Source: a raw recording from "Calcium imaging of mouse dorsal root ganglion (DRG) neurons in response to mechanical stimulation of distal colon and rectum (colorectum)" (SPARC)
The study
The authors keep thoracolumbar and lumbosacral ganglia connected to the colorectum ex vivo, stimulate the gut mechanically and then chemically, and record which sensory neurons respond and in which ganglia. It is part of a larger study of neurons innervating the colorectum.

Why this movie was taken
It is one of many recordings made to map such neurons, and was not chosen for what it shows. It films the L2 ganglion of a male mouse, 25.8 weeks, zymosan group. VGLUT2 sensory neurons express the calcium sensor GCaMP6f (brighter when calcium rises); widefield. The file name suggests graded distension (15 to 60 mmHg); onset times are not recorded. Top: fluorescence, reduced in size. Bottom: same field, aligned, each spot's rise over its baseline relative to its surroundings (black none, white 4%), lightly smoothed; it hides field-wide changes, and movement, focus shifts or debris can light it up. 175 frames, 0 to 34.8 s, one in 12 kept, so brief events may be missed. Scale not recorded.

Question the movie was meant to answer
Do any neurons in this ganglion change their calcium signal during colorectal distension, and if so, where and when?

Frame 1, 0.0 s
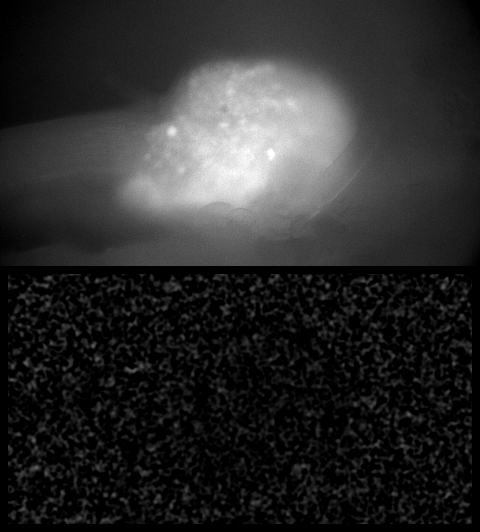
The L2 ganglion houses the cell bodies of sensory neurons, each with one axon that splits, one branch running to peripheral tissue and the other to the spinal cord. Most L2 neurons serve skin, muscle and other targets; from other work, only a small minority reach the colorectum, largely through the lumbar splanchnic nerve. When the gut wall stretches, mechanosensitive channels in those endings depolarize them, and spikes travel up the axon. Spikes that invade the soma open voltage-gated calcium channels, and GCaMP6f brightens within tens to hundreds of milliseconds, then fades more slowly. Graded distension should therefore reveal which somata belong to gut afferents and, if pressure timing were known, their thresholds. Zymosan is used elsewhere to sensitize these afferents, but one recording cannot show that.

At this moment the ganglion appears at rest. Its VGLUT2 somata glow as a packed, blurred mass at the end of a paler nerve or root, and two stand out sharply. Their brightness could reflect high sensor expression, raised resting calcium or a position near the focal plane, so it is not evidence of firing. The change map shows only noise, with no soma-shaped rise within the ganglion; a faint streak lies just outside its border.

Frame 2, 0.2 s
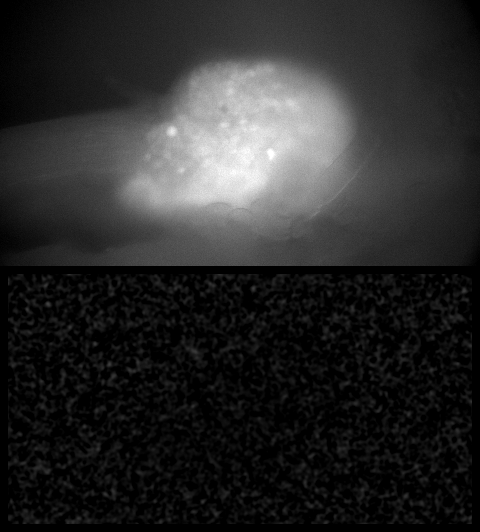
The L2 neurons stay quiet over these 0.2 s, with no soma showing a calcium rise that stands clear of its surroundings. The two prominent cell bodies keep the same brightness relative to their neighbours and produce nothing in the change map, so they still look like cells with a steady glow rather than cells caught firing.

The faint streak beside the ganglion has gone. A spike-driven GCaMP6f signal in a sensory soma usually takes several hundred milliseconds or more to fade as calcium is pumped out and unbinds from the sensor, so that streak was probably noise or slight movement. A weak, cell-sized smudge now at the ganglion's edge near the nerve stands slightly above this flicker, but one frame on a steep brightness edge cannot tell a neuron from a small shift of the tissue.

Either the colorectum is not yet being stretched, or no gut afferent in view is firing enough to load its soma with detectable calcium. Without pressure timing, these cannot be separated.

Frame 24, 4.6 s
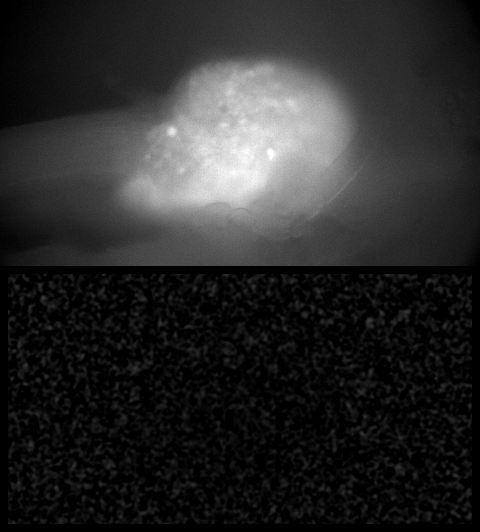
The L2 neurons remain quiet through these 4.4 s, with no soma giving a convincing calcium transient. The two prominent cells hold a steady glow, which further supports high sensor expression or focal position over a burst of firing.

One site deserves watching. A faint, roughly cell-sized patch at the ganglion's nerve-side shoulder, where I noted a smudge at 0.2 s, is lost in the noise by 0.4 s, returns at 1.8 s and comes and goes until about 4.4 s, fading by 4.6 s. A soma firing a few spikes, or one lying deep and blurred by scatter, could produce so weak a rise. However, a faint line along the outer side of the nerve margin accompanies it at 2.6 to 3.2 s and again at 4.0 to 4.4 s, although those two structures are well apart. A neuron has no reason to fire in step with the edge of a nerve, whereas one small movement could brighten both. The patch also matches no distinct cell and lies on a steep brightness edge. Local tissue movement is the likelier cause, and nothing here can be called a response to distension.

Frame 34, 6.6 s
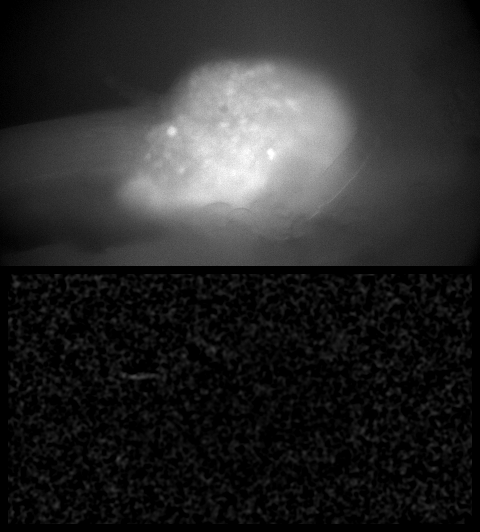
The whole ganglion jerks briefly, and its somata stay silent. Between 5.6 and 6.4 s the cell bodies, folds and nerve jump together by up to about a twentieth of a soma's width and are back by 6.6 s. A knock, a valve or a change of bath flow could do this, and so could a tug through the nerve; the movie does not report which.

The tissue's nerve-side border also moves by itself. A thin streak along the nerve margin appears at 5.2 s, is weak around 6.0 s, disappears at 6.2 to 6.4 s and returns more clearly at 6.6 s. Calcium entering axons could in principle brighten a nerve, but spikes should light fibres along more of its length, and the streak has a dark flank, as a displaced edge would. The shoulder patch shows at 5.4 to 6.2 s. When the streak is clearest, at 5.2 and 6.6 s, that patch is gone and a fainter spot lies slightly farther into the ganglion. An edge changing position does this; a soma would brighten in one place. The two prominent cells keep their steady glow.

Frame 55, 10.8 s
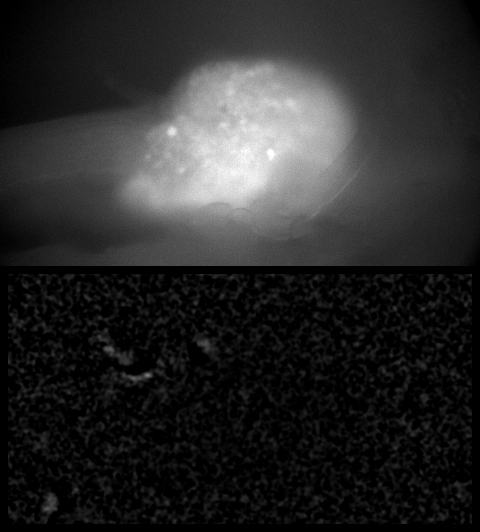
The nerve-side border of the ganglion is being displaced repeatedly, while the bulk of the ganglion stays in place and its somata remain silent. The nerve margin brightens with a dark flank at 8.6 to 9.0 s and 9.6 to 9.8 s, each time with a spot just inside the shoulder, and relaxes in between. The largest shift comes at 10.8 s, when the margin, a wisp of tissue beside it, the inner shoulder spot and a site near the nerve's opposite edge all brighten together. At the shoulder the place occupied earlier by the patch is now dark, with the bright spot beside it, farther into the ganglion. Firing somata should brighten as discrete cells that stay put; these sites follow tissue borders and come as bright and dark pairs.

The shoulder patch is therefore more likely a moving edge than a weakly firing soma. The two prominent cells show no rise.

Colorectal distension could tug on this border through the nerve, but bath flow could do the same, so the movement alone does not mark stimulus onset.

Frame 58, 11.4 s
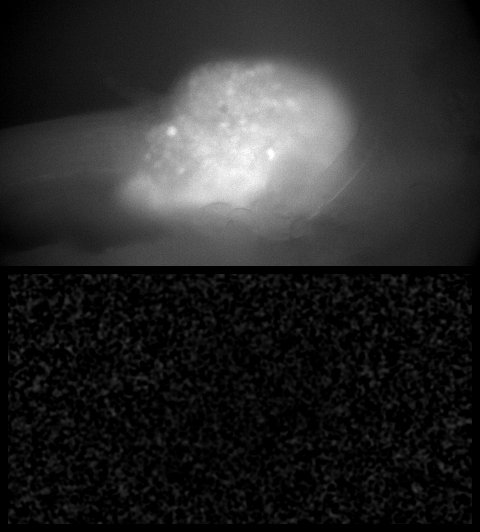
The displaced border settles back, and the L2 somata stay silent throughout. The site near the nerve's opposite edge dims first, by 11.0 s. The inner shoulder spot, the wisp and the nerve margin weaken but remain visible at 11.2 s, then vanish together by 11.4 s. The margin's dark flank disappears with it, which supports elastic recoil of displaced tissue: falling calcium would dim a bright cell but would not also erase a dark partner beside it.

The source is uncertain. The border has been shifting unsteadily from 6.6 to 11.2 s, close to the 5 s steps of 15, 30, 45 and 60 mmHg used in published work on the same mouse cross and a similar preparation (PMC6513768). A first, gentle distension could therefore be rocking it, but so could bath flow, because the ganglion as a whole has not moved. Spontaneous gut contraction is less likely if the bath contained nifedipine, as in that study.

The two prominent cells keep their steady glow, so there is no evidence of a gut afferent firing.

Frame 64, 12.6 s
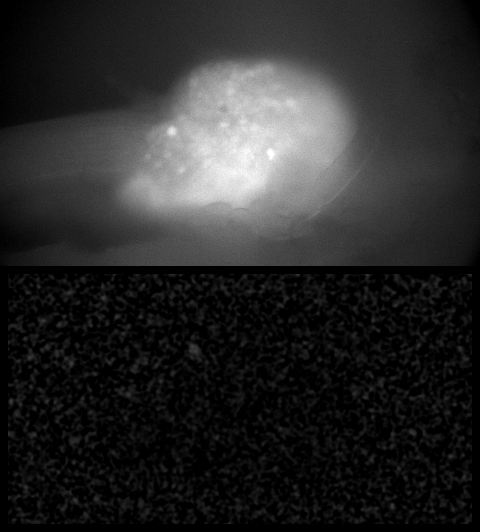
The shoulder edge probably returns to its resting place, and no L2 soma fires convincingly. The nerve margin flickers at 11.6 s with bright and dark sides reversed from 10.8 s, an overshoot that fits recoil, and has faded by 12.0 s. A compact patch then shows at the shoulder, faint from 12.0 s and clearest at 12.6 s. It lies where the patch sat before 6.4 s, at the spot that was dark during the large shift at 10.8 s.

This time it brightens without the nerve margin and with no obvious dark partner, so it is the best candidate so far for a weakly active soma. A cell firing repeatedly would add calcium faster than it is cleared, and GCaMP6f could climb over a few hundred milliseconds like this. The history of the site favours an edge settling back, because it has already gone dark and bright in step with tissue borders. A continued rise while the borders stay quiet would favour a neuron. The two prominent cells remain unchanged.

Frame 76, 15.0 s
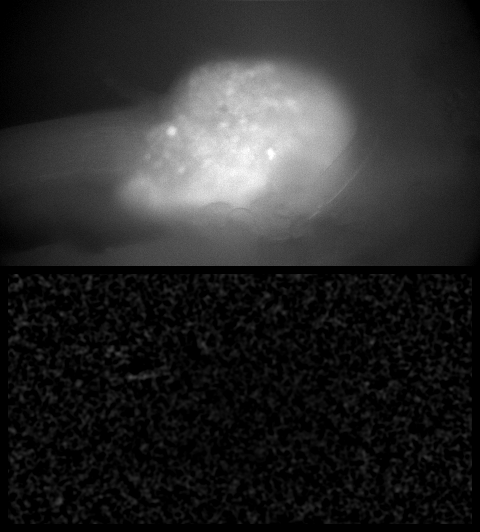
The ganglion begins to drift, and the case for an active neuron at the shoulder weakens. From about 13.4 s the cell bodies and nerve move slowly and together, obliquely toward the nerve; by 15.0 s they have gone only about a sixtieth of a soma's width. A rigid shift of the tissue like this needs a pull or a flow, not calcium.

The 12.6 s patch does not keep climbing as a firing cell might. It is lost in the noise by 13.0 s. What appears at 13.8 s and more clearly at 14.6 to 14.8 s is the other spot, farther into the ganglion, with darkness where the patch had been. The nerve margin brightens with its dark flank at the same times, strongest at 14.8 s and still clear at 15.0 s, together with the wisp. The same arrangement at 10.8 s makes a shoulder edge rocking between two positions the best explanation.

These episodes come at uneven intervals, so they give no sign of a steady rhythm. The two prominent cells stay steady, and no gut-afferent response is identified.

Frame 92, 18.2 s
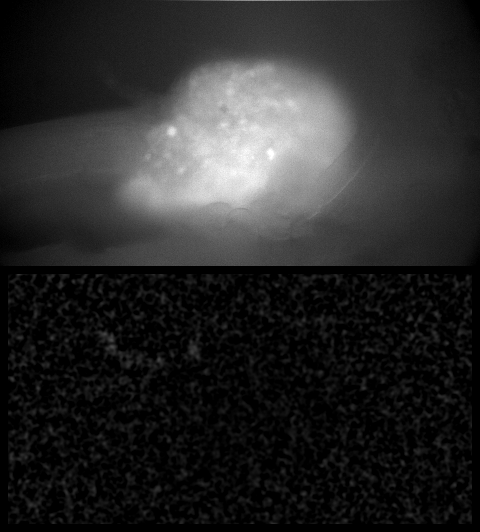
The ganglion springs back at the end of a slow displacement, with its somata still silent. Its small drift toward the nerve levels off by about 15.4 s, holds, and is undone between 17.8 and 18.2 s, so the tissue was displaced for roughly 4.6 s. That is near the length of one distension step in published protocols (PMC6513768), which makes a pull transmitted from the gut plausible, though a single small excursion cannot prove it.

Within that period the nerve margin and the inner shoulder spot keep brightening together, at 15.6 to 15.8 s and 17.0 to 17.2 s. At 18.2 s, as the ganglion returns, the pattern switches: the margin streak is absent, the outer shoulder patch comes back, and the wisp outside the ganglion brightens strongly with a faint band between them. Because the shoulder changes sides exactly when the tissue recoils, a mechanical cause is much likelier than a firing soma there, although a weak transient could hide beneath it. The two prominent cells remain steady, leaving no evidence of a gut-afferent response.

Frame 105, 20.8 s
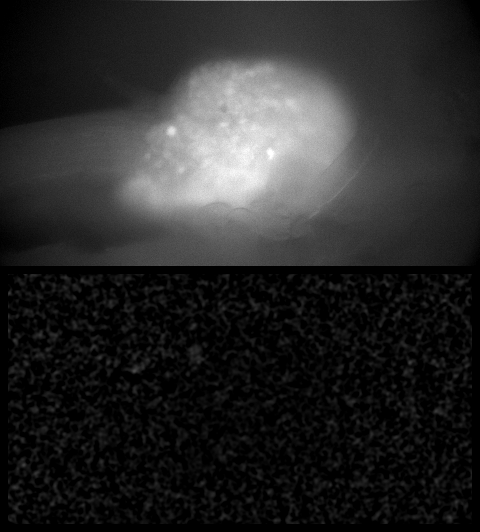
The whole ganglion jumps and is then held in its new position, yet no soma gives a convincing calcium transient. It rests from 18.2 to 19.6 s, then by 19.8 s the cell bodies, folds and nerve have all moved together toward the nerve by about a twenty-fifth of a soma's width, and they stay there through 20.8 s. A sudden, sustained pull fits a step of gut distension passed along the nerve better than random jostling; this is inferred, since no pressure is shown.

The border follows the same sequence. While the ganglion rests, the outer shoulder patch stays bright from 18.4 to 19.2 s, with a line on the outer side of the nerve margin. At 19.6 s the wisp flares, the outer shoulder goes dark and the inner spot appears, so the edge has switched sides just as the pull begins. Calcium rising and falling in fixed cells or axons would not trade places in this way. The outer patch is faintly back by 20.8 s. The two prominent cells remain steady, so no gut-afferent response can be assigned.

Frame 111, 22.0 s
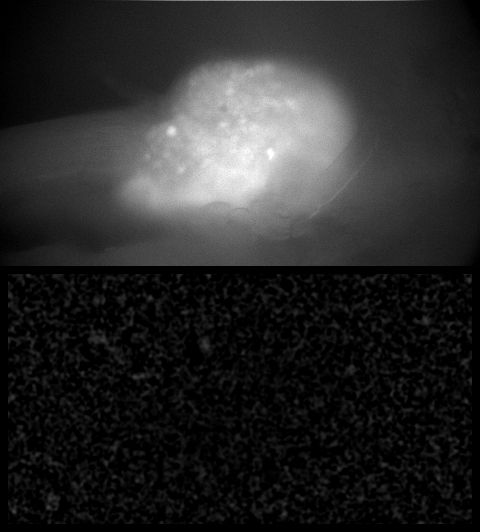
The ganglion remains held in its displaced position, and the L2 somata show no convincing calcium transient. Against that steady hold, its nerve-side border still rocks. The outer shoulder patch and the nerve margin both fade after 20.8 s and are lost in the noise by 21.4 s, followed by a brief lull. A dark patch is just discernible at the shoulder at 21.8 s. By 22.0 s a small bright spot lies beside it, farther into the ganglion, in the arrangement already seen at 10.8, 14.8 and 19.6 s.

A firing soma should brighten and fade in one place, so this repeated bright-dark pair fits a shoulder edge moving between two positions. The nerve margin, the wisp outside the ganglion and a faint site near the nerve's opposite edge also brighten at 22.0 s, as expected of one shared shift. The rocking is local, since the rest of the ganglion does not move with it. If the gut is being held distended, any afferents from this ganglion are not raising soma calcium visibly. The two prominent cells stay steady.

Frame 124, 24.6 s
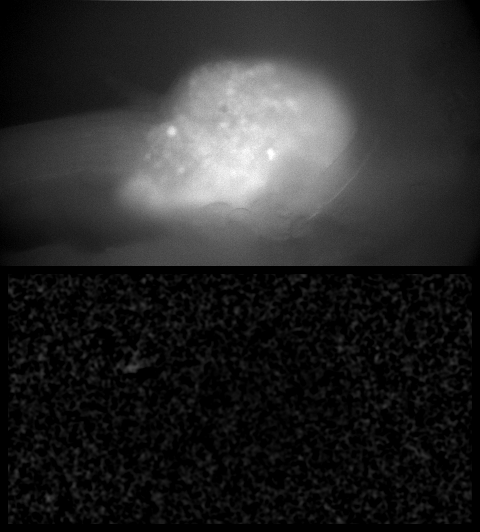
The ganglion is held still in its displaced position and then released, while its L2 somata remain silent. From 22.4 to 24.4 s it hardly moves, a cleaner test than the jumps around it. Only weak traces flicker at the nerve margin and shoulder, and no cell-shaped rise appears within the ganglion.

Between 24.4 and 24.6 s the cell bodies, folds and nerve all spring back together almost to where they rested before 19.8 s. The displacement therefore lasted about 4.8 s, with an abrupt start and end. Published distensions in a similar preparation are delivered by computer-controlled valves as 5 s steps (PMC6513768), so this was probably one pressure step reaching the ganglion as a pull on its nerve. Bath flow would not be expected to switch on and off so squarely.

As the tissue recoils at 24.6 s, the nerve margin brightens with a dark flank on the nerve side, and a faint arm extends toward the wisp. The prominent cells keep their steady glow. If the gut was distended, any afferent in view was below threshold, silent or firing too weakly to detect.

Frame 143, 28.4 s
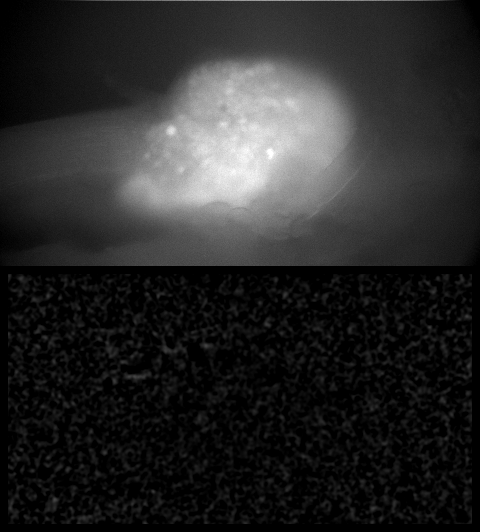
A second and larger pull displaces the ganglion, and its L2 somata still show no calcium transient. After resting from 24.6 to 26.0 s, the cell bodies, folds and nerve all jump toward the nerve by 26.2 s and creep farther, reaching nearly a tenth of a soma's width by 28.4 s. The jump comes about 6.4 s after the one at 19.8 s, is in the same direction and is roughly twice as large. A stronger step of gut distension would do this, although the pressure itself is not recorded.

The border changes with the same sequence. During the rest the wisp brightens at 25.0 to 25.2 s and the outer side of the nerve margin from 25.2 to 25.8 s. At 26.4 s the margin and the outer shoulder show together just after the jump, and both are gone by 27.2 s, leaving a quiet spell through 27.8 s in which no cell lights up. At 28.4 s the shoulder is dark with a small bright spot farther in, beside a bright margin line, as in earlier displaced periods. A neuron firing at the shoulder would not darken its own site. The two prominent cells stay steady.

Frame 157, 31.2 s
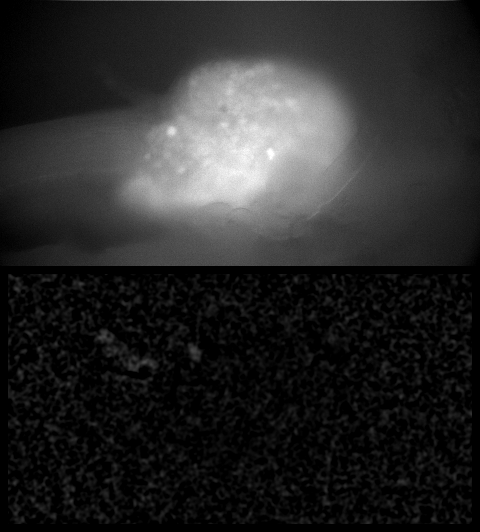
The second large pull ends, and the L2 somata have stayed silent through it. The ganglion is held displaced until 31.0 s and springs most of the way back by 31.2 s, after about 5 s. It has now been displaced three times, at about 13.4 to 18.0, 19.8 to 24.4 and 26.2 to 31.0 s, each time farther. In another L2 ganglion recorded in this dataset during graded distension, similar growing holds of about 5 s start every 6.5 s; in this ganglion during mucosal shear there are none. These are therefore probably successive distension steps pulling on the ganglion through its nerve, although the pressures cannot be read from the movie.

During the hold the nerve margin, inner shoulder and wisp flicker weakly together near 29.2 and 30.4 s, but no cell-shaped rise appears. At 31.2 s, with the recoil, the wisp brightens along its length with a dark band beneath it, and the shoulder is bright where it was dark at 28.4 s. The same switch accompanied the recoil at 18.2 s, so a rocking edge explains it better than a soma firing. The two prominent cells remain steady.

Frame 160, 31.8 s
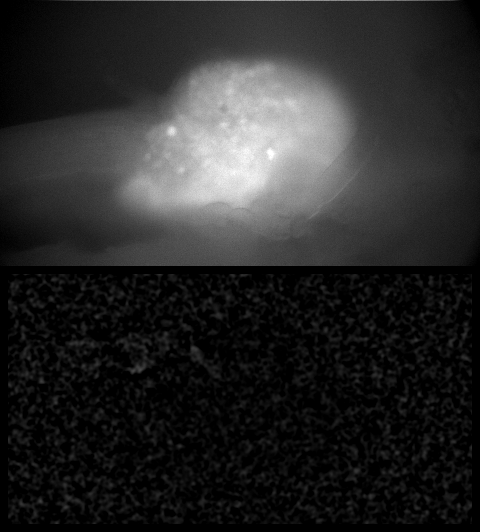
The ganglion stays near its resting position after the recoil, and the L2 somata show no convincing calcium transient. The cell bodies barely move between 31.2 and 31.8 s, so what continues is a readjustment of the loose tissue at the nerve-side border. The outer wisp loses its brightness by 31.4 s, and dark patches mark its former place at 31.6 s. It has most likely moved on or drifted out of focus, since calcium merely returning to baseline should not leave darkness behind. The nerve margin stays bright on its outer side with a dark band beneath.

The shoulder patch outlasts the wisp, staying bright for at least 0.6 s, as a GCaMP6f transient could. Its outline does not help, since it is drawn out into a faint oblique streak by 31.8 s and has varied before. Its timing favours movement: it sits at the outer position it also took before 6.4 s and when the ganglion rested at 18.4 to 19.2 s, and it accompanies the outer margin line again. The two prominent cells remain steady, and no gut-afferent response is identified.

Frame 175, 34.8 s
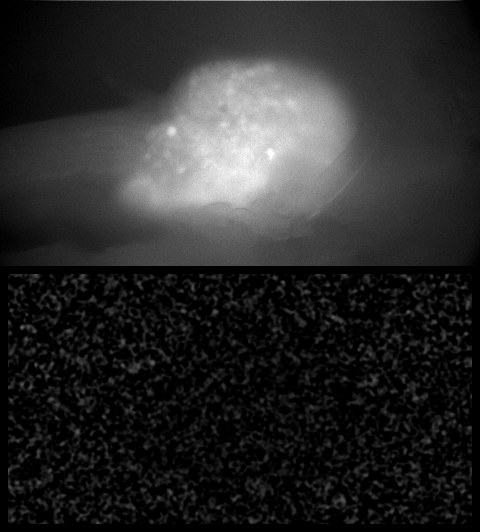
The L2 ganglion ends the recording near its resting position, with no neuron showing a convincing calcium transient. The shoulder patch stays at its outer place, compact at 32.4 s, dimmer at 33.0 to 33.2 s, brighter at 33.8 s and lost in the noise by 34.8 s. The outer side of the nerve margin dims and recovers with it, which favours shared movement of the border over a weakly firing soma. Folds and a fine fibre at the opposite border are also slightly displaced, because the whole ganglion has come to rest a little short of where it began, as tissue that has crept under repeated pulls might.

The two prominent cells stay steady to the end, consistent with high expression or focal position. No fourth large pull follows. If the three growing displacements were distension steps, the colorectum was probably stretched while these cells were watched, so an absent stimulus is a less likely reason for the silence. Few colorectal afferents in L2, thresholds not reached, endings cut or poorly connected, somata out of focus and brief events between sampled frames all remain possible.

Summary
L2 sensory neurons link peripheral tissues to the spinal cord, and at most a small minority should supply the colorectum. Gut stretch opens mechanosensitive channels in their endings; spikes reaching the soma admit calcium, which brightens GCaMP6f. In this movie no soma shows a convincing transient. Two prominent cells glow steadily from 0 to 34.8 s, probably reflecting high expression or focal position.

What changes is the tissue's position. The whole ganglion is displaced toward its nerve and held three times, at about 13.4–18.0, 19.8–24.4 and 26.2–31.0 s, by about a fiftieth, a twentieth and a tenth of a soma's width, springing back after each. A brief jerk at 5.6–6.4 s is separate. The nerve margin, an outer wisp and the nerve-side shoulder also rock. The shoulder has two positions that trade brightness: an outer patch, mainly before 6.4 s, at 12.0–12.6, 18.2–19.2 and 31.2–34.4 s, and an inner spot, mainly at 6.6–11.2, 13.8–17.2, 19.6–23 and 28.2–30.4 s. Each rises with its own side of the nerve margin. This is a moving edge, not a firing cell.

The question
I found no neuron with a convincing calcium change, so I cannot assign a place or time to any response. The steps were probably delivered: published distensions last 5 s at 15, 30, 45 and 60 mmHg (PMC6513768), the holds last about 5 s and grow, and another L2 ganglion filmed during graded distension is displaced at the same spacing of about 6.5 s. A first step at about 6.6–11.4 s would fit that spacing and the start of the border rocking, but the ganglion itself did not shift then. This timing is inferred from movement, since pressure was not recorded.

The movie argues against strong firing in well-focused somata. A simulated soma rise of 2%, fading over 0.6 s, was found in about nine of ten trials; a 1% rise was mostly missed. Weaker or briefer activity, deep cells and field-wide changes could escape. The silence suits the anatomy: tracing from the mouse distal colon labels mainly L6, then S1 and T13–L1, and that study does not list L2 (PMC11263295). The frames at 0.0 and 34.8 s lack soma-shaped rises; those at 10.8, 18.2 and 24.6 s show border changes with dark partners or recoil. The shoulder at 12.6 s is the best candidate, but it is weak and probably mechanical.

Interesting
1. The ganglion may record the stimulus as a pull. I am confident of the three holds and fairly confident that they are distension steps transmitted through the nerve, because the same ganglion shows no such holds during mucosal shear. Logging gut pressure with the video, and slackening or cutting the nerve near the gut, would test this. Gut contraction is a weaker explanation if the bath contained nifedipine, as in the published preparation.

2. Two somata stay much brighter than their neighbours without detectable transients. They may express more sensor, hold higher resting calcium or simply lie in focus. Their steadiness is clear; its cause is not. Focal stacks, a calcium-insensitive reference, and high potassium followed by ionomycin could distinguish these and show whether the cells can respond.

3. No spontaneous or step-locked transient is evident in this zymosan-group ganglion. Intracolonic zymosan increases the pain response to distension and recruits silent afferents in other work (PMC6288476), so the quiet may mean few colorectal cells in L2, severed connections or poor detection. I favour the first with low confidence. Full-rate recording, splanchnic nerve stimulation and retrograde tracing from the colorectum would test them.

